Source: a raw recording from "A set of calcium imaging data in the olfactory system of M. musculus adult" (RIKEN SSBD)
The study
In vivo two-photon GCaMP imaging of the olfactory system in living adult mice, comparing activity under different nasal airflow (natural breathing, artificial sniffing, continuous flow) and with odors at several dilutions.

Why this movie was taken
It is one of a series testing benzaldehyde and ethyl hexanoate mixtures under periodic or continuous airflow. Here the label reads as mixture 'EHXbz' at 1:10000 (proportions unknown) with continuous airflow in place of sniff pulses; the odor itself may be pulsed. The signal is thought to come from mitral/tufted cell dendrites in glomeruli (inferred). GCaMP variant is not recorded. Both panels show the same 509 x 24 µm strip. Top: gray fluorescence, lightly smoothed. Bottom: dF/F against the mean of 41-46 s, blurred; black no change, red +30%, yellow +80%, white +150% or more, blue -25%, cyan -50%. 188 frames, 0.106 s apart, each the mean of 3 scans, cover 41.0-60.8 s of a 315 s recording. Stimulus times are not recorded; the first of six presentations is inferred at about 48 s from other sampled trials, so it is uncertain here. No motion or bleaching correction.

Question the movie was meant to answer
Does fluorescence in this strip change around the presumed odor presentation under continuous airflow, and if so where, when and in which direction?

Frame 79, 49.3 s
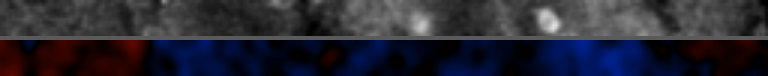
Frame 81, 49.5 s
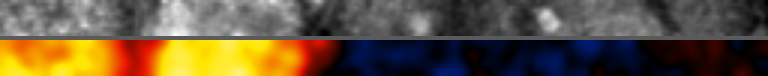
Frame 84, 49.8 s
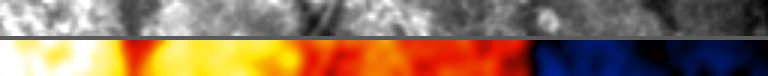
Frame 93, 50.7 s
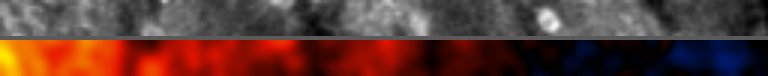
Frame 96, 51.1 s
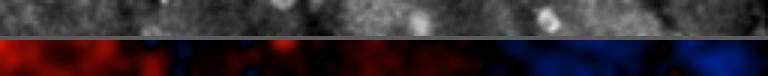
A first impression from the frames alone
The odor response comes as two waves, and the central territory lags in both. Shown: the first-end glomerulus peaks at 49.7 and 50.2 s, and the leader also dips and returns. The central territory peaks at 49.8-49.9 and 50.5 s, about 0.2-0.3 s behind the other two at onset and at the second peak. Steady airflow should remove sniff packaging, so a roughly 0.6 s structure needs a source. Inference: pulsed odor delivery, residual breathing in the nose, or a circuit rhythm could set the waves. Slower receptor drive or a local relay could set the lag. Because the lag repeats, a general slowness at first onset is not enough. A fixed delay per cycle fits better.

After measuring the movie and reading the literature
Odor response comes twice; one region lags 0.2 s
In four recordings from what looks like one patch of a mouse's smell center, two neighboring regions brighten in two bursts about 0.6 s apart after an odor and a third starts about 0.2 s later, under pulsed or steady nasal air; the bursts may come from pulsed odor delivery, but that and the cause of the delay were not tested.

Untested first: there is no valve, flow or breathing record, no receptor-axon imaging and only the first of six presentations per movie. Causes are therefore inference.

What is seen is solid. In 4 of 4 movies the first-end glomerulus and its neighbor, the leader, respond in two near-equal waves, and the central territory starts 0.18-0.23 s after the leader. A distinct second central wave occurs in 3 of 4; movie 26 shows a shoulder. In the main movie the leader peaks at 49.66 and 50.25 s and the central territory at 49.90 and 50.60 s. The delay is a step at one tissue border, as expected for separate glomeruli. It is unchanged in unclipped pixels and in both halves of the strip. Averaging three scans did not create it: simulated zero lag never reached 0.18 s. The excerpt does prevent any statement about later presentations, and all four movies seem to share one field.

What sets the waves? In 2 of 2 continuous movies the leading glomeruli repeat after 0.58-0.59 s, with ranges including the 0.60 s machine cycle, while clean-air signals lack a consistent 1.66 Hz rhythm. Pulsed odor is the simplest reading. Against it, the leader in movie 25 has a weak 1.66 Hz component (R2 0.23), and in the periodic movies the first-end glomerulus repeats after 0.53 and 0.55 s, so spacing does not read the clock exactly. Residual flow pulsing and bulb rhythm remain open.

What sets the lag? A delayed copy of the leader fits better than a slow-filtered copy clearly in 3 of 4 movies and nearly ties in one. So delay over general slowness is mostly supported, but a fixed delay per cycle is not established: the second peak lags more in 4 of 4, within noise. The central second wave is weaker, clear of 1 in 3 of 4. In the periodic movies the lag is not the clean-air phase, which is 0.35 s.

The nearest paper opened, PMC6597857, already reports glomerulus-specific latencies of this size; PMC8059884 reports adaptation over successive inhalations. What is left is a similar lag under continuous flow, in 2 of 2 movies. The likely source, Iwata and colleagues 2017, was known only through a summary.

I conclude: a repeatable, ordinary latency difference, plausibly seen through pulsed odor. Valve timing, the remaining presentations and receptor-axon imaging would decide cause.

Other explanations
1. Residual breathing or flow pulsing gates the odor (about 20%). For: weak 1.66 Hz component in B of movie 25. Against: absent from B in 27 (R2 0.03) and from A, C1, D, E in both continuous movies. Not excluded without a flow trace.
2. Bulb rhythm, or on/off response to one odor step (about 20%). For: multiphasic output responses are known; wave spacing is not exactly the machine period in the periodic movies. Against: similar equal waves in A and B in 4 of 4.
3. Slow filtering or threshold makes the lag (about 20%). For: movie 26 nearly ties. Against: low-pass alone is worse in 3 of 4, and a threshold adds little to delay. Threshold at the receptors is not excluded.
4. Local relay or inhibition from the leaders (about 20%, overlaps the main reading). For: central second wave attenuated. Against: no perturbation or input imaging.
5. The lag is the ongoing airflow phase (unlikely). In 2 of 2 periodic movies central trails B by 0.35-0.36 s before odor but 0.18-0.22 at odor half-rise; A trails B by 0.43-0.46 s before but 0.04 after. A's clean-air rhythm is weak (R2 0.15, 0.48), so its phase is less secure.
6. Scan, binning, motion or clipping: does not explain 0.2 s.

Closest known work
Nearest: PMC6597857 (opened). Artificial inhalation, two-photon imaging; receptor input latencies are glomerulus- and odor-specific (197-321 ms, 25th-75th percentile), mitral/tufted cells later and more variable. Same: latency differences of this order. Left as new: only that a similar lag is seen under continuous flow in 2 of 2 movies.
PMC8059884 (opened): glutamate onto mitral/tufted dendrites varies in onset latency between glomeruli; successive inhalations facilitate, adapt or suppress. Same: lag plus attenuated second wave. Differs: sniffs, different sensor.
PMC12506969 (opened): summary of Iwata 2017, the likely source.
PMC3027679 (opened): in rats continuous clean flow induces no slow rhythm. Same: no consistent baseline rhythm. Differs: field potentials.
PMC7378796 (opened): sniff-locking; calcium delay 75-100 ms. Differs: no steady flow.
PMC8127944 (opened): mitral/tufted glomerular signal follows odor fluctuations. Differs: awake, plumes, wide field.
PMC12236928 (opened): early and late glomeruli in a sniff; late ones limited by lateral inhibition. Differs: awake, optogenetics.

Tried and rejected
Movie 23 could not be opened. Some 20/50% rises in a check were mis-detected and replaced by a check. Fixed delay per cycle: not established (lag larger at peak 2 in 4 of 4, bootstrap ranges reach zero). Exact match of waves to 0.60 s: fails in the periodic movies for A (2 of 2) and B (1 of 2). Flow effect on central attenuation: ranges overlap; dropped. C1 second-peak ratio below 1 has bootstrap upper limits of 0.96, 1.04, 0.71 and 0.94, so attenuation is clear of 1 in 3 of 4. C1 column half-rises near 0.6 s in B columns of movie 28 pick the second, larger wave. The first binning simulation used a window that could pick the second wave and gave meaningless values (-0.57 to 0.06 s for zero lag, about -0.34 for 0.2 s); it was redone with a bounded window. Additive airflow phase as the cause of the lag was dropped.

